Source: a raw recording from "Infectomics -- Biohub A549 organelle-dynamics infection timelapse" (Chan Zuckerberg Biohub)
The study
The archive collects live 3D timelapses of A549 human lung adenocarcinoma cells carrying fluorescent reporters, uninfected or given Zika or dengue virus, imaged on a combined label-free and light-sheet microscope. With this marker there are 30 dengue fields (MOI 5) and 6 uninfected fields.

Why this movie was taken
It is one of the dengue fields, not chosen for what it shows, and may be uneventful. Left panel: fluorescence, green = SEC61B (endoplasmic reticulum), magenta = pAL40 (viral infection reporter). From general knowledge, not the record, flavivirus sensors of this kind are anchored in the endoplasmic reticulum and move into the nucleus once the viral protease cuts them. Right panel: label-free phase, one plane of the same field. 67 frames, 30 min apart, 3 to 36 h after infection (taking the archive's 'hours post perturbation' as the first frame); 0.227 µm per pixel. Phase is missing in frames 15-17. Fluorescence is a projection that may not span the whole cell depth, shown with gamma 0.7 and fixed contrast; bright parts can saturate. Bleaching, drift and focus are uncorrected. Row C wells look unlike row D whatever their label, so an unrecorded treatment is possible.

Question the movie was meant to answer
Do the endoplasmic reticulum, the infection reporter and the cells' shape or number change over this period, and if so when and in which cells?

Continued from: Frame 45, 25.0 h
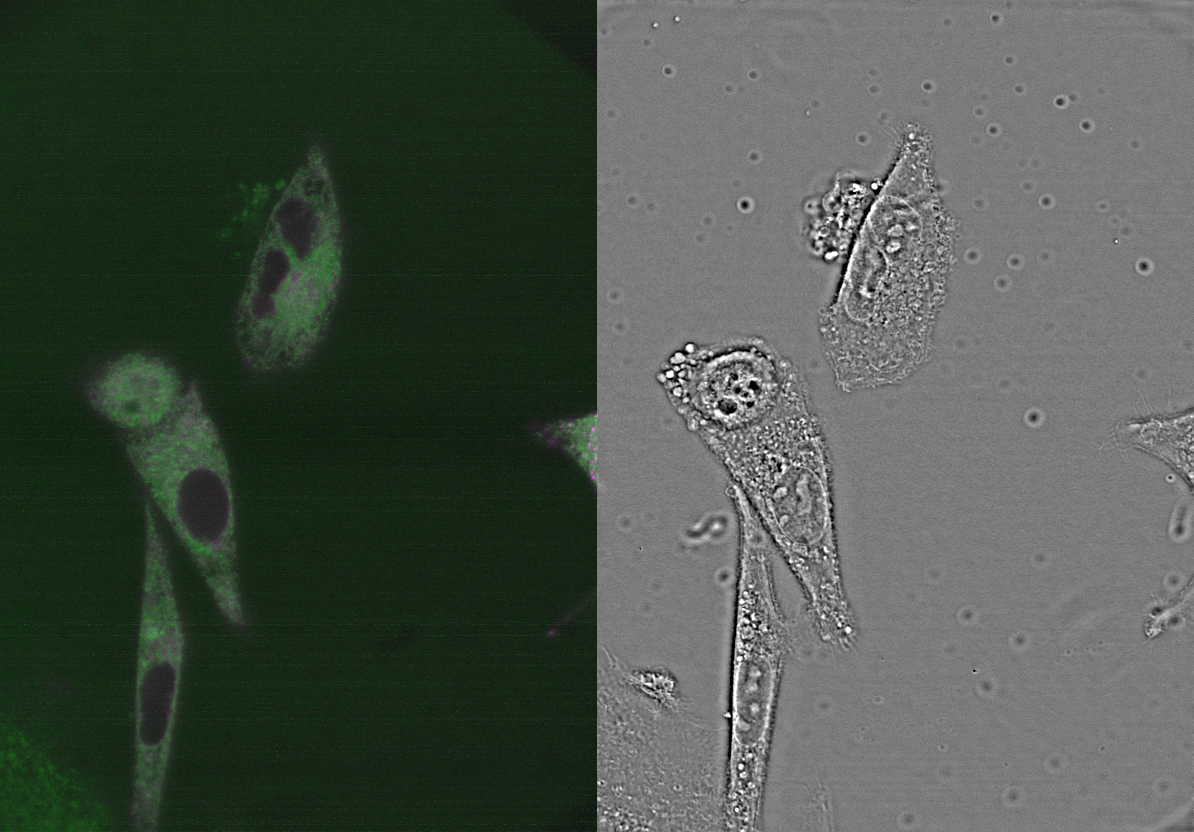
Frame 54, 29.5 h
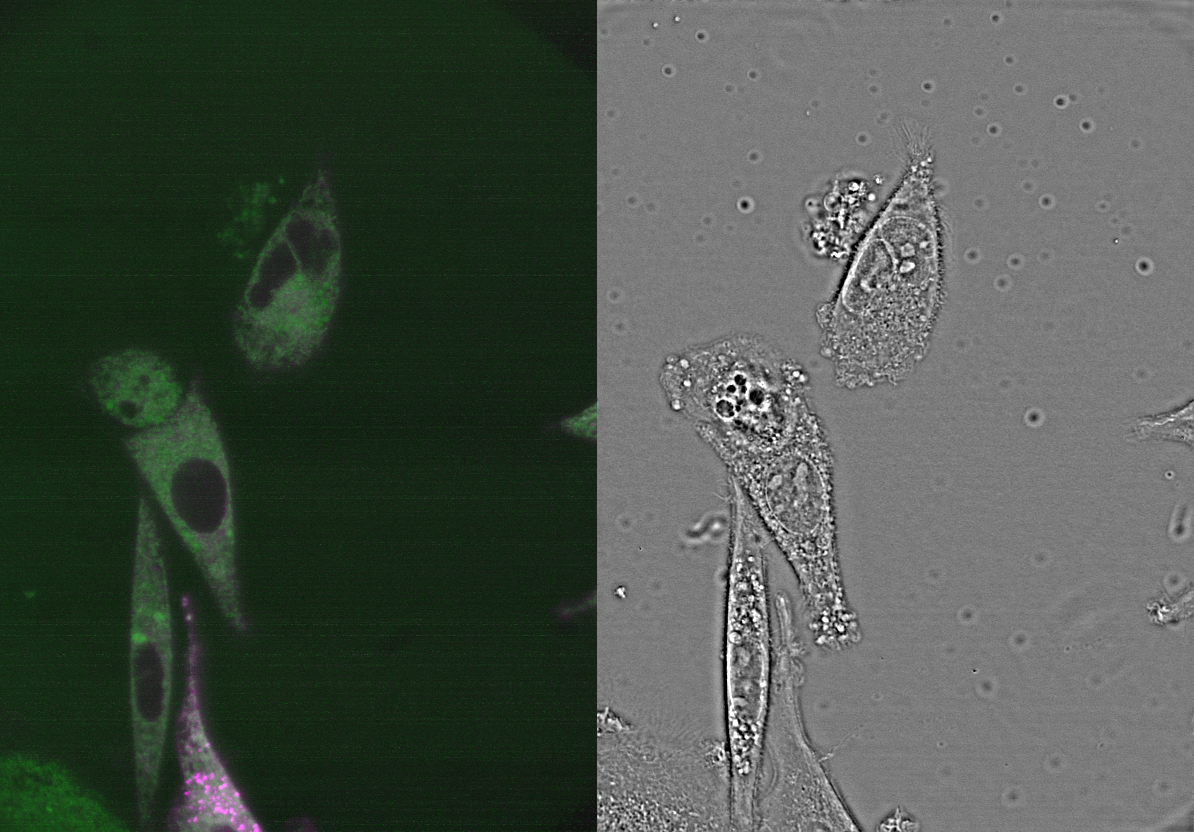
The surviving cells keep their shapes fluid, and no readable nucleus gains pAL40, so protease cleavage remains unsupported. The upper cell's margin changes: its surface beads scatter by 27.0 h, then give way to a flatter, ruffled skirt by 29.5 h. Its ER disc does not spread with that skirt; it shrinks slightly and loses pAL40 faster than the neighbour does, so this may be relaxed cortical contraction or the neighbour's own lamella beneath it. Several dark inclusions in phase now match SEC61B-free gaps, strengthening the vacuole or lipid-droplet reading.

The spindle-shaped cell beside the middle cell narrows, squeezing its nucleus, and phase granules become prominent. Small SEC61B spots beside that nucleus already coincided with pAL40 puncta at 23 h. By about 24 to 26 h they have given way to patches of roughly 5 µm², more than twice as bright as the surrounding ER, and by 29 to 30 h these hold little or no extra pAL40. ER stacking alone should concentrate both membrane proteins, so selective SEC61B accumulation or an ER-derived body is plausible; viral membrane remodelling is possible but has no reporter support.

The compact cell's tip narrows onto retraction fibres while blebs edge its other end. Its nuclei now press together across a thin SEC61B-lined boundary.

A strongly pAL40-positive cell enters by 28.0 h behind a thin process. Its bright puncta are cytoplasmic, probably endolysosomal or aggregated reporter. With its nucleus unseen, they do not demonstrate infection.

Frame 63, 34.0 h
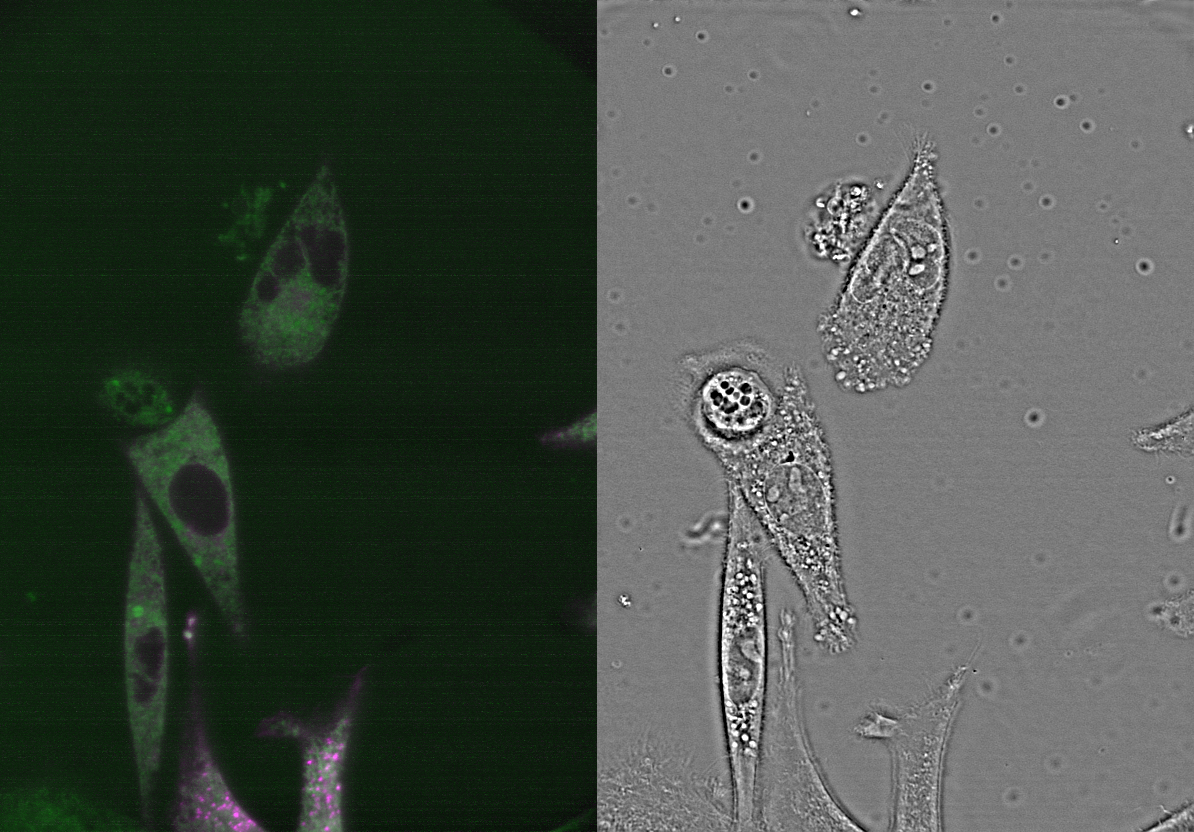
The upper cell is collapsing into a sphere. Its SEC61B-filled disc shrinks gradually from about 31 h, to roughly half its earlier area. By 34.0 h phase shows a small, sharply bounded ball packed with dark vacuole- or droplet-like inclusions, inside a thin skirt that may be its own lamella or the neighbour's. It retains ER but little pAL40 and shows no clear nucleus, resembling the earlier remnant before it fragmented. Death, or early engulfment by the neighbour, is plausible; nothing ties it to dengue.

The spindle cell's paired SEC61B patches become one dominant spot by 34.0 h, with no matching excess of pAL40, when strands cross its nucleus, probably folds or overlying ER. The pAL40-rich cell sends up a second arm by 31.0 h that forks by 34.0 h, while its first process thins behind a bright tip, as in searching migration; phase joins the arms, suggesting one cell. Visible nuclei still gain no pAL40, leaving cleavage unsupported.

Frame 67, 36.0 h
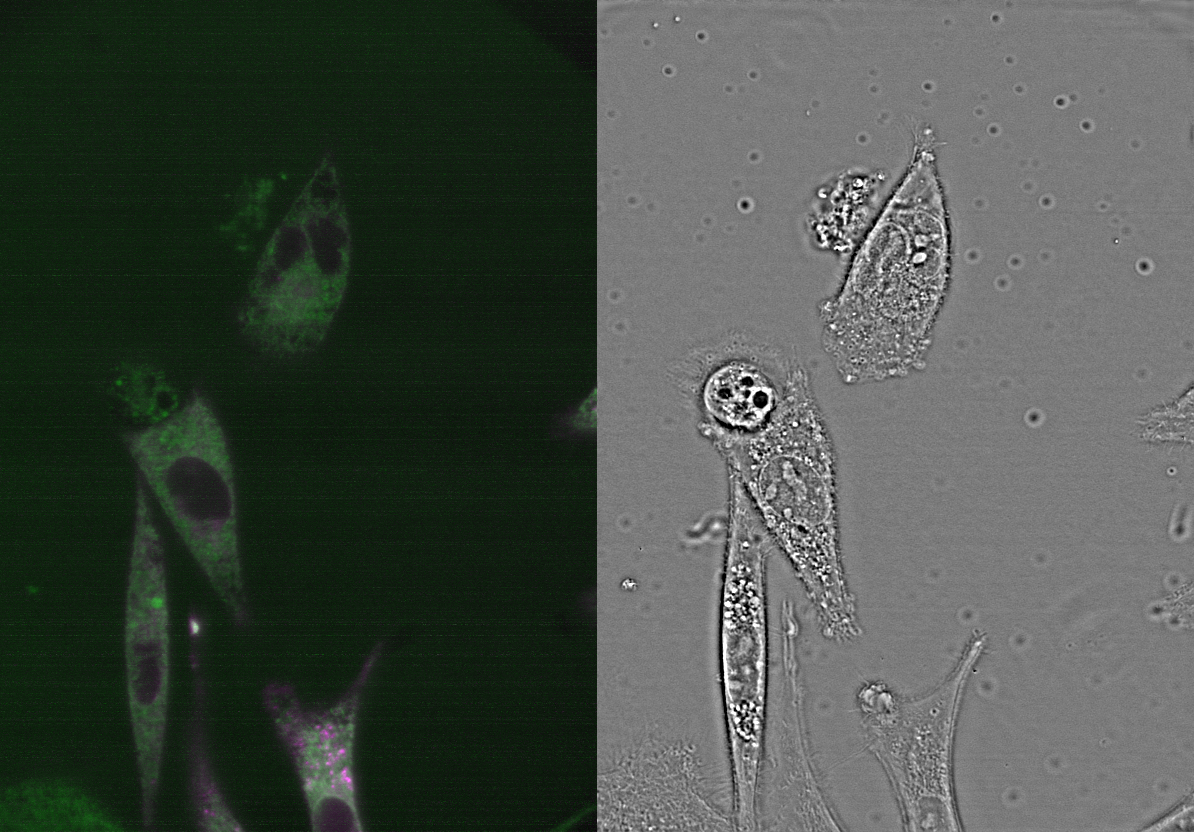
The pAL40-rich cell shifts its body toward its forked arm, and its nucleus edges into view by 36.0 h. That nucleus carries a diffuse pAL40 haze but stays dimmer than the surrounding cytoplasm, so even this strongly expressing cell gives no clear evidence of protease cleavage. Its other process empties of puncta and becomes a thread ending in a bright knob, while the forked arm's shorter branch retracts and re-forms as a rounded ruffle.

The collapsed upper cell neither fragments nor recovers. Its many inclusions become fewer and larger, with SEC61B edging them, as expected if vacuoles or droplets fuse and press the ER aside; this is probably degeneration, though its cause is unknown.

The spindle cell keeps its SEC61B spot, while the strand across its nucleus comes and goes, favouring folds or overlying ER. Its phase granules gather at both ends of the nucleus. The compact cell's smallest nuclear profile disappears again.

Over 36 h, cells move, deform and sometimes die, but no readable nucleus convincingly reports infection. Uncleaved reporter does not prove they are uninfected.

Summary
SEC61B marks ER whose network stretches, retracts and repacks as each A549 cell migrates. ER often covers and uncovers nuclei without lasting envelope damage. At 3 h the tapered body looked like one object, but it was two cells, which pulled apart from about 8 to 11.5 h and stayed in contact. The upper partner contracted and beaded; its nucleus was last visible at 18 h, and by 20.5 h it was an ER-filled disc. Its margin flattened near 29.5 h but the ER disc never grew, and from about 31 h it collapsed to less than half its area, a vacuolated ball beside its healthy-looking partner. The compact cell, probably binucleate, reversed polarity repeatedly. The rounded body attached to it broke up between 12 and 13.5 h. Other cells crawled in from 5 h onward behind pAL40-rich, SEC61B-poor ruffles. Nuclear pAL40 in the middle cell fell about 60% by 7.5 h and almost 90% by 36 h, roughly in step with its cytoplasm.

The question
Shape and ER distribution change throughout in every trackable cell, as expected from migration. Lasting decline is limited to the rounded body (12–13.5 h) and the upper cell (18–36 h). Cell number changes through arrivals, one departure and these losses; I saw no division. The reporter does not switch: in the middle cell the nuclear signal is about half the cytoplasmic one at 3 h and mostly 0.3 to 0.45 of it afterwards, and the arrivals with readable nuclei stay in the same low range. The readout itself works, because in two row D dengue fields most nuclei were bright with pAL40 by 17.5 h, and one followed nucleus rose from 0.3 to about 5 times its cytoplasm. A similar reporter in other cells moves from about 8 h after infection (PMC9640912). Another row C dengue field resembles this one and the uninfected row C fields. So these cells show no detectable productive infection, whether because virus did not establish or because an unrecorded row C treatment blocked it; the movie cannot say which. The edge cell lacks readable pAL40. The deaths need not be viral, since an uninfected row C cell also broke up into blebs late in its movie.

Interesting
1. Resident cells lose both markers and their pAL40 puncta, while late arrivals have bright puncta (20.5, 36 h). Uninfected residents lose about 80% of nuclear pAL40 over the first 20 h too, so repeated illumination is the likeliest cause, not infection. Reduced protein synthesis could add to it. Imaging at a lower light dose would separate these.

2. Both degenerating bodies end up rounded against or within a healthy neighbour (11.5, 36 h), and one neighbour is probably binucleate. This could be engulfment of dying cells or entosis; in adherent cancer cells, entotic hosts are more often multinucleate (PMC5505699). My confidence is low. Membrane and lysosome labels in 3D, with a caspase reporter, would show which cell encloses which and how it dies.

3. The spindle cell forms dense SEC61B patches from about 24 h, one of which persists to 36 h. Earlier spots there also held pAL40, but by 30 h the patches hold no clear excess of it, although the reporter should share the ER membrane. That argues against simple ER crowding and for selective SEC61B accumulation or an ER-derived body. Refractile granules also gather at both ends of its nucleus; they may be lipid droplets or lysosomes. Viral replication membranes are an unlikely explanation without reporter cleavage. My confidence in the patches is good, in their cause low. Staining for lysosomes, lipid and dsRNA, or correlative electron microscopy, would test this.

